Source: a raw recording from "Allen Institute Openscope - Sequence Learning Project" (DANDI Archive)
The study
Head-fixed mice on a running wheel passively watch three 2 s natural clips (A, B, C) while two-photon microscopy images four visual cortical areas at two depths each. It asks whether neurons come to predict a trained sequence, and whether several areas do so.

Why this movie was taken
It is one of many recordings, not chosen for its content; it may be uneventful. Mouse 686381 (male, 118 days, Cux2-CreERT2;Camk2a-tTA;Ai93) has no earlier A-B-C training on record. Upper-layer excitatory neurons in posteromedial visual cortex (PM), 175 µm deep, express GCaMP6f, brighter when a cell fires. Left: fluorescence. Right: same field, dF/F against each pixel's median in the clip, 0% black to +77% white; flickering speckle is noise. 142 frames over 59.32 s (about 0.42 s each, 4 raw frames averaged), 1.21 µm pixels, smoothed, motion-corrected by the authors; one plane. No bleaching correction. Stimulus onsets (s): A -1.2, 0.8, 6.8, 8.8, 10.8, 16.8, 24.8, 26.8, 42.8, 44.8, 54.8; B 2.8, 4.8, 12.8, 22.8, 34.8, 50.8, 52.8; C 20.8, 28.8, 32.8, 40.8, 46.8, 48.8, 56.8; grey 14.8, 18.8, 30.8, 36.8, 38.8, 58.8. Running: 33-48 cm/s (3 s means).

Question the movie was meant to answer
Which cells change brightness, when, and does this relate to clips, grey screen or running?

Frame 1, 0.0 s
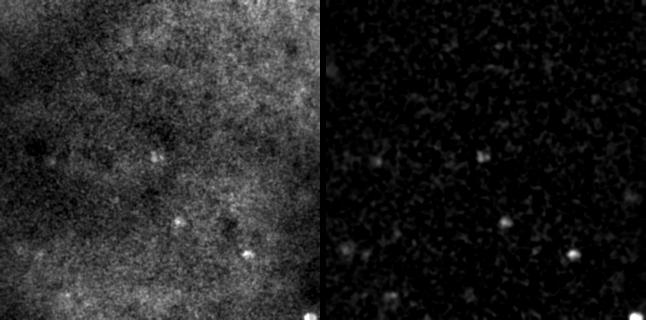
The field holds layer 2/3 excitatory neurons of PM, a higher visual area that receives input from V1 and other cortical and thalamic sources. Spikes open voltage-gated calcium channels, and the calcium that enters binds GCaMP6f and brightens the cell. Because the indicator decays over hundreds of milliseconds, each 0.42 s frame reports recent firing rather than single spikes. The diffuse glow between cells is mostly neuropil, the mixed dendrites and axons of labelled neurons; the round dark gaps within it are probably unlabelled or quiet cell bodies, or vessels in cross-section.

The experiment asks whether particular neurons follow clip A, B or C, grey screen or running, and eventually whether they learn to predict order. This mouse has no recorded sequence training, so any responses here should reflect existing visual tuning and behavioural state.

Activity is now sparse, 1.2 s into clip A in a fast-running mouse. Four compact, roughly soma-sized sources stand clearly above their own medians, strongest in the lower-right corner, and a few fainter ones lie toward the left and lower left. The central source is split in two, perhaps adjacent cells or one soma with a dim nucleus. Most of the population is silent or firing too little to detect. Running need not raise activity here: in a large survey of mouse visual areas, running speed correlated positively with activity in V1 but on average negatively in PM during stimuli [PMC8967903]. One frame cannot separate its influence from a response to A.

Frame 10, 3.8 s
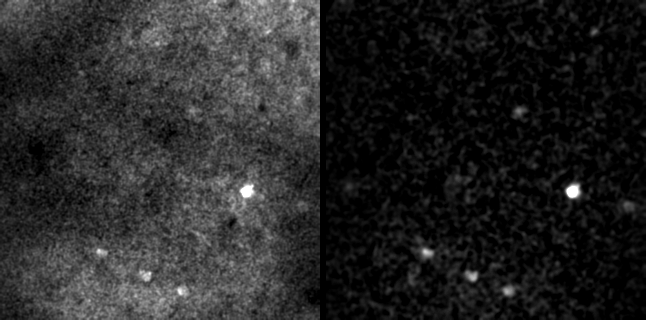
PM has switched from one small set of active neurons to another as clip A gave way to clip B. The central, lower-central, lower-right and corner cells from the first note mostly fade around the end of the first A, then light up again during the second. They are staggered: the central cell is brightest about 0.5 s into the clip, the lower-central cell at 0.9 s, and the lower-right cell late. Their relative brightness 1.2 s into the first A fits that order, so each cell is probably driven by a particular moment of the film. The match is imperfect: a lower-left cell, weak at 1.2 s and bright only at 1.6 s in the first A, is already bright by 0.9 s in the second and stays so. An upper-left cell flares at 0.9 s, a moment of the first A that was not sampled.

By 1 s into B those cells are quiet. A cell right of centre, already rising at 0.6 s together with a fainter source above centre, is now very bright, and three cells along the lower part of the field have joined it. Running alone would not readily explain such an exchange of cells, so clip tuning is now likelier, though B has been seen only once. The lower-central cell's fall within 0.8 s suggests a brief burst followed by GCaMP6f decay.

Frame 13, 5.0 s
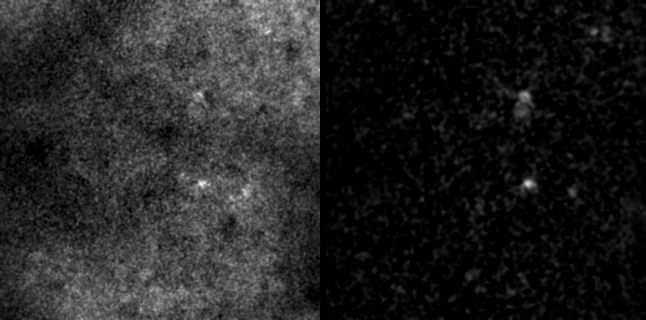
PM works through a relay of brief responses in the second half of clip B, then falls nearly quiet as B restarts at 4.8 s. The lower-left cell is already fading at 1.4 s into the clip, just as its two lower neighbours reach their brightest. Those two dim by 1.8 s, when a new cell near the centre comes on to the left of the strong right-hand cell. That right-hand cell stays above the display ceiling through 1.4 s, so its true peak is hidden, and then drops within one frame. This suggests firing stopped and GCaMP6f was left to decay.

The staggering supports the idea that different cells prefer different moments of a clip. Steady running would not readily produce this order.

At 0.2 s into the second B, the new cell is fading and two adjoining sources are active above centre. The upper one is new and may be responding to the restart or to B's last moments. The lower one was also active early in the first B and had faded since, so its return already hints at drive by B's opening. If the tuning is real, the right-hand cell should light up again within about a second.

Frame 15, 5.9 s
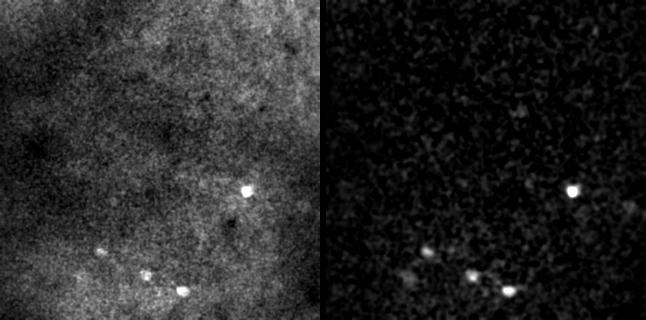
PM replays its clip B response on the second showing, so the test set in the last note is passed. The right-hand cell, faint at 0.2 s into the clip, is strongly active by 0.7 s and brighter still at 1.1 s, when the same three cells along the lower part of the field appear together within one frame. The first B recruited these four cells in the same order and at nearly the same delays. A recurring spontaneous ensemble or steady running would be unlikely to keep that time, so the cells are probably driven by particular moments of the film. Two showings remain a small sample.

An immediate repeat clearly does not silence these neurons, though the display ceiling hides any modest adaptation in the right-hand cell. The cell near the centre is gone by 0.7 s. The two sources above centre part ways: the upper one fades while the lower one brightens to a peak at 0.7 s, nearly its delay in the first B, which fits drive by B's opening. Whether the upper one answers B's restart or its ending is still open.

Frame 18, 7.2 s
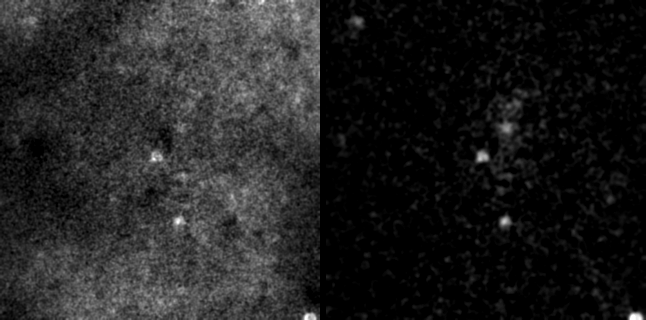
PM finishes its second pass through clip B and hands over to a set resembling its earlier clip A response. The lower-left cell fades by 1.5 s into B, while its neighbours remain strong. A late pair near the centre then turns on, the left member first and the right one just beside it at 1.9 s. In the first B only the right member was clear, so the late phase recurs with a partly different membership. The right-hand cell stays at the display ceiling through 1.5 s and then falls, as before, strengthening the case for film-driven timing.

By 0.4 s into A, the B cells have largely gone, and the central, lower-central and corner cells have returned. A's set therefore survives two intervening B clips, as expected for tuning to film content rather than drifting or continuous activity. The central soma has a dim interior, favouring one cell with an indicator-poor nucleus.

The diffuse activity above centre is now strongest in a third source, just below the earlier pair, that was also active 0.5 s into the previous A; it is probably an early-A response. The pair's upper member adds only a faint signal, possibly left from B's ending. A faint upper-left group starts just before A, so A's onset cannot have triggered it.

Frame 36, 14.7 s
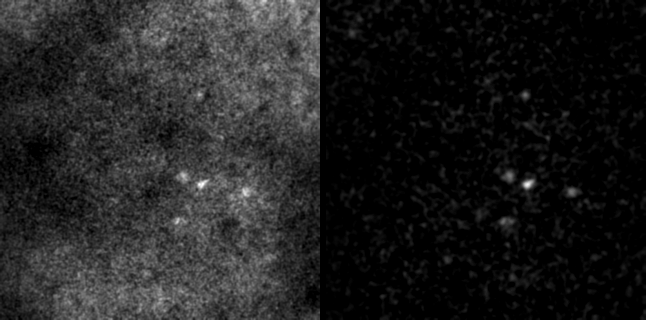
PM reuses its A and B ensembles, but response strength varies. Three A clips in a row again recruit the central, lower-central, lower-left, lower-right and corner cells. The lower-central cell reaches the display ceiling 0.9 s into the second A, its earlier preferred moment. The lower-right cell keeps its late timing but weakens: strong 1.6 s into the first A, in the third it is dim at 1.4 s and only moderate by 1.8 s. The lower-left cell does the opposite and is more than twice as bright in the second and third A as in the first. Their different behaviour makes a uniform running effect unlikely; repetition could plausibly raise one cell's response and lower another's, though trial variability is also possible.

By 0.7 s into B, the right-hand cell is bright with one lower cell. At 1.9 s it has faded and two adjacent cells near the centre are on, repeating B's late phase for a third time. The lower-central cell also glows weakly, so its preference for A is probably not exclusive.

The earlier pair above centre separates in time: the lower source peaks at 0.7 s, as in both previous B clips, and the upper one appears at 1.9 s. A shared onset response is therefore unlikely. Grey has not begun, so it cannot explain these late signals.

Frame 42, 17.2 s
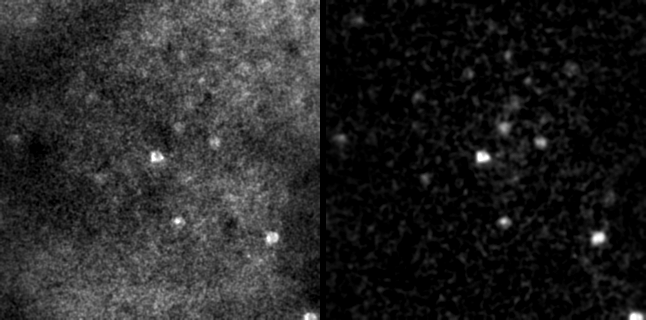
PM replaces its film relay with a smaller grey-screen relay, then re-engages its A ensemble within about half a second of the next clip. The late-B pair near the centre fades over the first 0.8 s of grey, consistent with firing having stopped and GCaMP6f decaying. Background dF/F also drops during grey and recovers with A, probably reflecting weaker, film-driven neuropil input, though screen-light leakage could contribute.

Grey recruits its own cells. A cell left of centre turns on 0.3 s into it, persists throughout and is fading by 0.4 s into A, making it a candidate for grey or clip-offset tuning. A cell at the top edge and a small upper cell come on from 1.2 s, and an upper-left cell from 1.6 s, peaking at the changeover; these late onsets are hard to explain by the offset alone. The upper source above centre peaks after B ends, but it began beforehand, so grey cannot be its sole trigger.

The central cell saturates the display near its usual moment in A, now after grey rather than a clip, so that timing needs no preceding clip. A strong early cell at lower right is not the usual late lower-right A cell, which is still quiet, but a neighbour that was at most faint in earlier A clips; the preceding grey may have favoured it.

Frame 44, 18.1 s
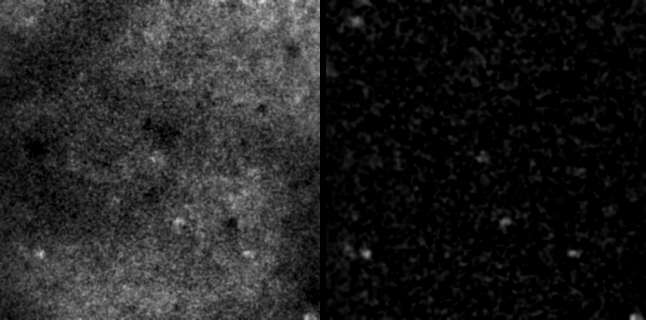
PM moves through clip A as a relay, with different neurons firing at successive moments of the film. The central cell, brightest 0.4 s into A, dims by 0.9 s, just as the lower-central cell reaches the display ceiling and an upper-left cell flares. By 1.3 s all three have faded and the lower-left cell is coming on. The central and lower-central cells keep the timing seen earlier, although grey preceded this A, which favours film content over the preceding clip or steady running as their main drive. The lower-central cell's steep fall within one frame again fits a short burst followed by GCaMP6f decay.

The neighbour at lower right that fired early in this A is nearly gone by 1.3 s, while the usual lower-right A cell, just below and to its left, appears at 0.9 s and persists. That cell's late timing is therefore intact, and the two neighbours, a few tens of micrometres apart, answer different things. The corner cell outlasts most others but is weakening, perhaps because it fires over a longer part of A.

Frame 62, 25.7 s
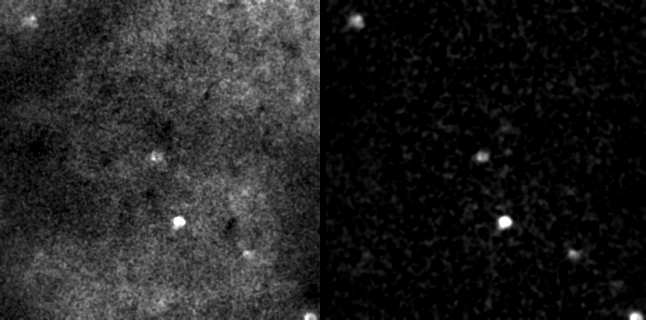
PM answers four visual conditions with largely different sets of neurons. In its second grey, the cell left of centre is bright at 0.6 s, still on but weaker at 1.8 s, and off by 1.1 s into C. Grey followed B last time and A now, so this cell probably signals blank screen or clip offset generally. The small upper cell and an upper-left cell come on from about 1 s, as in the first grey, so a late-grey response also repeats; the top-edge cell does not take part. A right-hand group is active at 0.6-1.0 s, and background dF/F falls only after it quiets, which ties the background more to local activity than to lost screen light.

C then recruits an upper-left cell of its own and cells at the top, upper right and lower left, with a left-edge cell following, all barely engaged by A or B. C has been seen only once, so their tuning is untested. A lower cell saturates at C's end and is still bright 0.3 s into B, so late-C activity carries over.

B and A then return on schedule: the right-hand cell saturates and the late-B pair appears by 1.6 s into B, while the lower-central cell saturates 0.9 s into A, with the upper-left, late lower-right and corner cells also active. Above centre, the lower source again peaks 0.8 s into B, fitting B's opening. The upper one is on both at the change from C to B and as B gives way to A, so it follows transitions or B's ending rather than B's opening alone.

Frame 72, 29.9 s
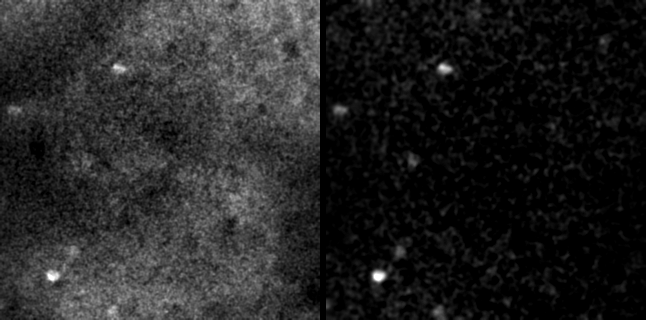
PM runs through its clip A relay twice, then switches to a different ensemble for C. About 1 s into each A, the lower-central cell reaches the display ceiling alongside the upper-left, central and corner cells. By 1.7-1.8 s only the late lower-right and lower-left cells stand out, and just after each clip change the field is nearly quiet. This repetition points to film-timed bursts followed by GCaMP6f decay.

The lower-left cell differs between repeats: undetectable at 0.9 s and weak at 1.7 s into the first A, but strong at both 1.0 and 1.8 s into the second. It was also stronger in every earlier A that followed another A than in those that followed B or grey. That consistency makes chance less likely and suggests that repetition, or A as the preceding clip, boosts it.

By 1.1 s into C, C's upper-left cell and cells at the left edge and lower left are active. They resemble the first C response, although A rather than grey came before, which strengthens the case for C tuning. The lower-left C cell is a neighbour of the A cell, so nearby neurons can prefer different clips.

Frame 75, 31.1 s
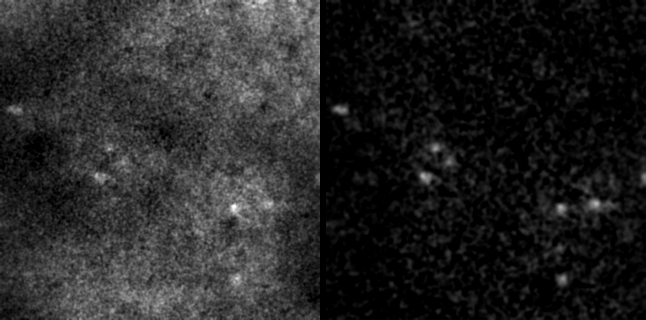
PM finishes clip C as a relay, then a different group fires when grey arrives at 30.8 s. C's upper-left and lower-left cells fade sharply by 1.5 s into C, as the left-edge cell strengthens and a cell near the right edge flares for a single frame, its moment in the first C too. At 1.9 s a lower cell reaches the display ceiling, then dims in grey. It is the cell that saturated at the end of the first C and spilled into B, so the spill does not depend on what follows: its firing had stopped and GCaMP6f was decaying.

By 0.3 s into grey, three neighbouring cells left of centre and others toward the right have appeared within one frame. The left group includes the earlier grey candidate, now seen after B, A and C, so its response appears not to depend on the preceding clip. Such prompt onset fits clip offset or the change to blank. The right-hand members were active 0.6-1.0 s into the second grey but not in the first, so they are less tightly tied to offset. Background dF/F has not dropped but risen slightly with the group, arguing against lost screen light as its main source.

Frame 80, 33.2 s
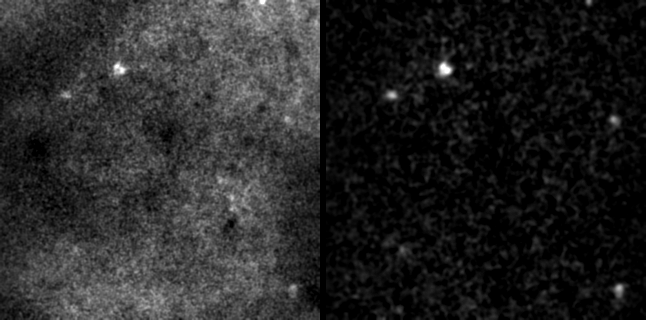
PM works through grey as its own relay, then brings in another set as clip C starts at 32.8 s. The main grey cell left of centre peaks 0.8 s into grey, outlasts its two upper neighbours, then fades over more than a second. That is slow for GCaMP6f decay after one burst, so firing probably tapers off, as expected of an offset response rather than steady blank-screen drive. A cell at the top edge, near baseline at 0.3 s, saturates the display from 0.8 s and drops only after C begins. It also fired late in the first grey but not in the second. A small upper cell brightens strongly by 1.2 s, and an upper-left cell joins at 1.6 s, as both did late in the two earlier greys. PM therefore has a repeatable late-grey phase as well as an offset response.

Neuropil dF/F falls over the first 1.2 s of grey as the onset group quiets, and recovers 0.4 s into C, consistent with restored film drive.

By then C's own upper-left cell is at the display ceiling, with weaker cells at right and lower right. The late-grey upper-left cell was still on at C's onset and fades as C proceeds, so it is not film-driven.

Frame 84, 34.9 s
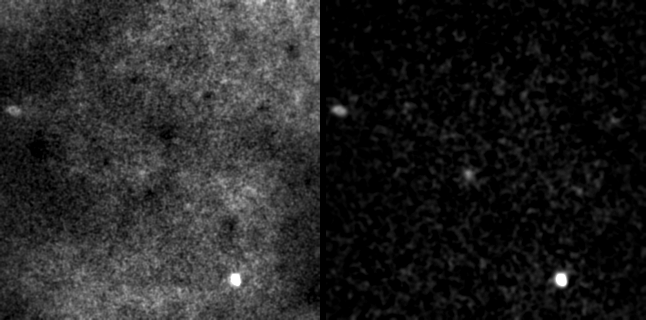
PM runs through its clip C relay for a third time. The upper-left cell peaks about 0.9 s into C, together with a lower-left cell and weaker cells at the top and bottom of the field. This lower-left cell is not the one that dominated the first two C clips but its neighbour, weaker then; the usual cell now barely responds, so two nearby neurons have exchanged prominence. The active one has mostly faded by 1.3 s, as the left-edge cell comes on. The left-edge cell peaks near 1.7 s, when the lower cell begins to rise. The upper-left, left-edge and lower cells appeared in the same order in the previous C, which followed A rather than grey, so film content is their likeliest drive; steady running would not set that order.

The lower cell reaches the display ceiling 0.1 s into B, but it was already active before B began. This is another case of late-C activity spilling into the next condition.

The lower-left cell drops within one frame, fitting a short burst. The upper-left cell fades over about a second, so its firing probably tapers off. A faint central source appears at the switch, probably too early to assign to B.

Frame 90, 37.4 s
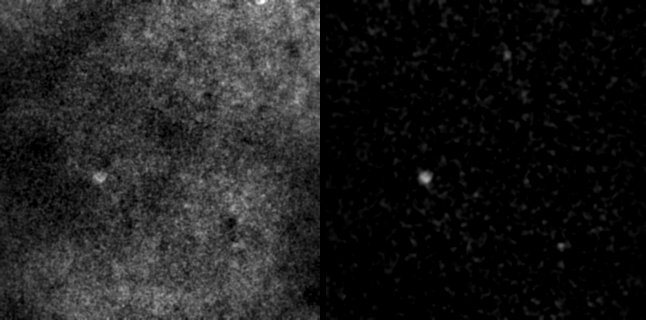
PM plays its clip B relay through once more, then recruits its grey cell as the film ends. The right-hand cell is active 0.5 s into B and at the display ceiling at 1.0 and 1.4 s. Two lower cells join at 1.0 s and the late-B pair at 1.8 s, again favouring film timing over steady running. The lower-left member, earlier a reliable partner, is at most faint, so participation varies between showings.

The late-C cell is clearly weaker by 0.5 s and gone by 1.0 s, as carry-over decay predicts. The pair above centre appears early in B, again after C, supporting drive by B's opening. Its lower member outlasts the upper; 0.2 s into grey only a source near the upper position returns, so the two probably have different tuning.

The left-of-centre cell emerges faintly then and is clear by 0.6 s, its fourth grey in a row. Its earlier neighbours are silent, making their grey tuning less certain. Background dF/F has fallen by then, consistent with weaker neuropil input.

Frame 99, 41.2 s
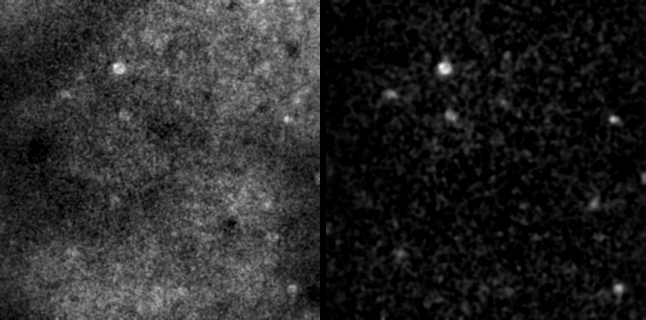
PM answers film offset once, while slower grey cells stay active far into four seconds of continuous grey. The left-of-centre cell is strong until 1.1 s, off by 1.9 s, and silent 0.7 s into the second grey, when the screen had not changed. This favours offset over steady blank-screen drive. The top-edge cell again responds with a delay, holding at the display ceiling from 1.1 s until about 2.7 s into the blank period, across the moment when grey simply repeats, then dims before C. Its response therefore lasts well over a second and can end without a clip. The small upper cell stays weakly on, and the upper-left late-grey cell glows from about 1.9 s.

At 40.4 s, about 0.4 s before C, the left-of-centre cell, a brighter upper neighbour and cells toward the right reappear together, and background dF/F rises. The group resembles the one that fired as film gave way to the third grey, so these cells can be recruited without an offset. A spontaneous event, eye movement or arousal change is possible; saccade-responsive neurons are known in PM, though few in layer 2/3 [PMC10506534]. Anticipation cannot be inferred from one event.

By 0.4 s into C, that group is fading, its right-hand members slowest, as the upper-left C cell comes on with weaker right and lower-right partners, matching C's early phase after grey before.

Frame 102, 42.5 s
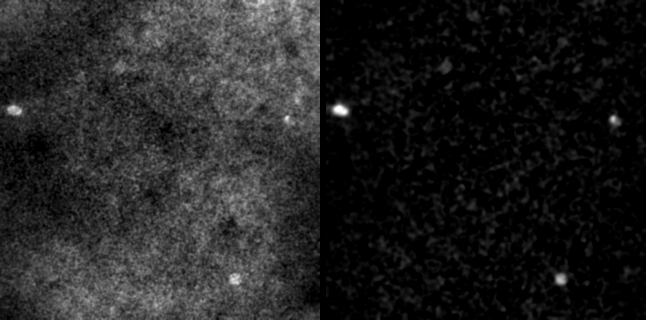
PM runs its clip C relay for a fourth time, at nearly the same delays, even after four seconds of grey and the activity burst just before onset. The upper-left cell reaches the display ceiling 0.9 s into C with the top and bottom cells and both lower-left neighbours, the pair that had alternated in prominence in earlier C clips. The left-edge cell switches on by 1.3 s and saturates at 1.7 s, when the late-C lower cell appears. That order strengthens the case for film-driven timing, and the preceding burst evidently did not derail it. Steady running would not set such a sequence.

Response strength and duration still vary: the top cell is stronger than in the last C, and both lower-left cells are still clearly on at 1.3 s. The top cell then drops within one frame, fitting a burst that has ended, with GCaMP6f decaying. A small source near the right edge dims at 0.9 s and returns, so it does not follow the relay's single-pulse pattern.

If the lower cell follows its earlier course, it should brighten further and spill into A.

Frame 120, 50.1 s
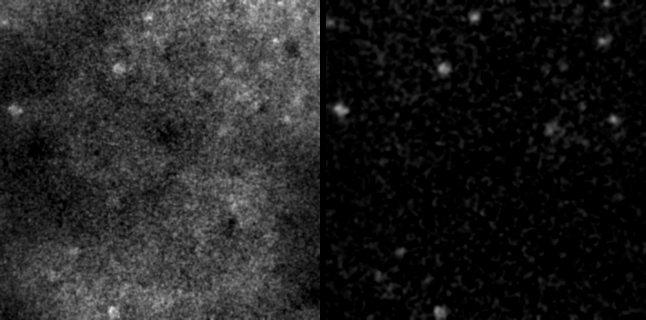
PM plays clip A twice and then clip C twice, exchanging one ensemble for the other as the film content changes. As predicted, the late-C lower cell saturates 0.1 s into the first A and fades to about a third of that within one frame. At 1.0 s into this A, the central, lower-central, late lower-right, corner and upper-left A cells are active. At 0.2 s into the repeat the lower-right cell is declining from its late peak, so it is carry-over. The corner cell had nearly faded by the end of the first A and is bright again, so it has been re-excited by A's opening. The lower-left A cell is absent 1.0 s into the first A and moderate at 1.4-1.8 s, but clear by 1.1 s and stronger at 1.5 s in the second, repeating its preference for an A that follows A.

C then brings its own upper-left cell to the display ceiling by 0.7 s. As that first C ends, the left-edge cell is dimming and the late-C lower cell saturates at the changeover.

This is C's first immediate repeat. By 1.3 s the upper-left cell is weakening and the left-edge cell is on, alongside top, bottom and right-side cells. The order therefore survives repetition, as film drive predicts. At this moment the left-edge cell lies within the range of earlier C clips, so repetition has not detectably weakened it.

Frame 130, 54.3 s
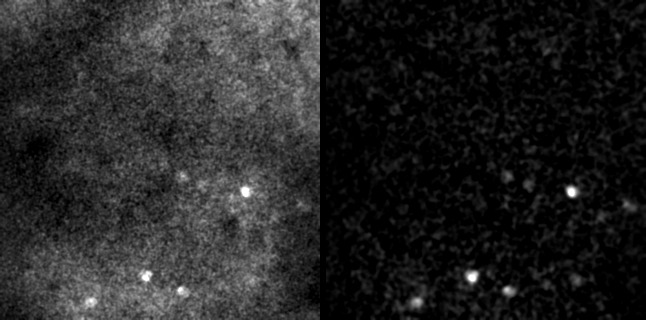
PM finishes clip C and plays its clip B relay twice, with stable timing but variable participation. The late-C cell is at the display ceiling 0.1 s into B, about half that by 0.5 s and nearly gone by 0.9 s, repeating the spill-over seen at earlier C-to-B changes: firing has probably stopped and GCaMP6f is decaying. The left-edge C cell fades over the same period.

The right-hand B cell is weak at 0.5 s, near the display ceiling at 0.9-1.4 s and dark 0.2 s into the repeat, then returns by 0.6 s and is again near the ceiling from 1.1 to 1.5 s. Only one lower partner is strong at 1.4 s into the first B, but both usual ones are at 1.5 s into the second, joined by a lower-left cell. That cell lies below the original lower-left partner and has come on around 1.5 s in earlier B clips; the original partner, strong only in the first two B clips, stays weak in both. The repeat therefore did not suppress the main partners; trial variability or changing state may explain the gain.

Above centre, the lower source appears 0.5-0.9 s into both Bs, after C and after B, supporting drive by B's opening. The upper source leads it each time and is stronger in the repeat, just after a B ended, so the two differ in tuning.

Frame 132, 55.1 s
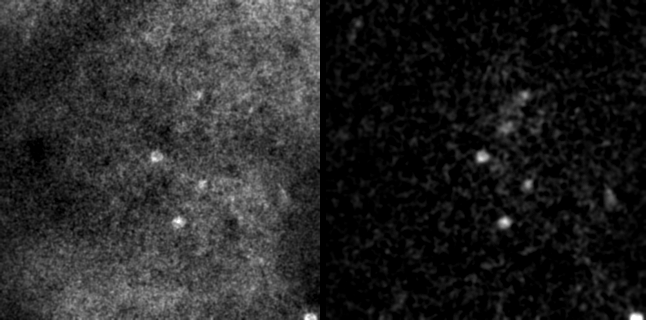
PM completes clip B's late phase and hands over to the A ensemble within 0.3 s of A starting. The right-hand B cell falls from near the display ceiling to about a third of it within one frame, and its lower partners dim with it, as expected if firing stopped and GCaMP6f is decaying. The late-B pair, just detectable 1.5 s into the clip, rises by 1.9 s. Its right member is much stronger and is still fading in A, while the left has nearly gone.

The central, lower-central and corner A cells, undetected just before the switch, are then on together, with the corner cell at the display ceiling. This resembles the earlier B-to-A change, supporting drive by A's opening rather than by steady running.

The diffuse activity above centre combines two sources. The upper one began to rise in B's last moments and peaks after the switch, as it has at most B endings, now followed by A instead of B or grey. The lowest one, below the earlier pair, has been on early in every A so far and is absent early in B. The pair's lower member, the early-B source, is weak here, so its preference for B's opening still holds.

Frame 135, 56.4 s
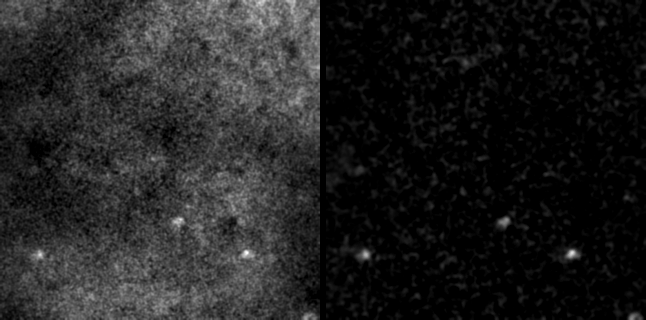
PM runs through its clip A relay in the familiar order, now straight after two B clips. The central cell reaches the display ceiling 0.7 s into A, is faint by 1.2 s and is gone by 1.6 s. The lower-central cell also saturates at 0.7 s but stays there at 1.2 s, when the late lower-right cell joins it; the lower-left cell follows at 1.6 s. This staggered hand-over again favours film-timed bursts over a uniform running effect.

Duration still varies: the lower-central cell had faded by 1.3 s in an earlier A, so it probably fired longer here. The corner cell also holds at the ceiling to 1.2 s, then falls sharply, as expected when firing stops and GCaMP6f decays. The lower-left cell is clear in this A, so it does not need an immediate repeat, but it comes late and weaker than in any A that followed another A, so repetition probably boosts it.

The late-B trace and the activity above centre have faded by 0.7 s. For the early-A source there, that is its usual brief course at A's opening; for the upper source, it fits a short response to B's ending.

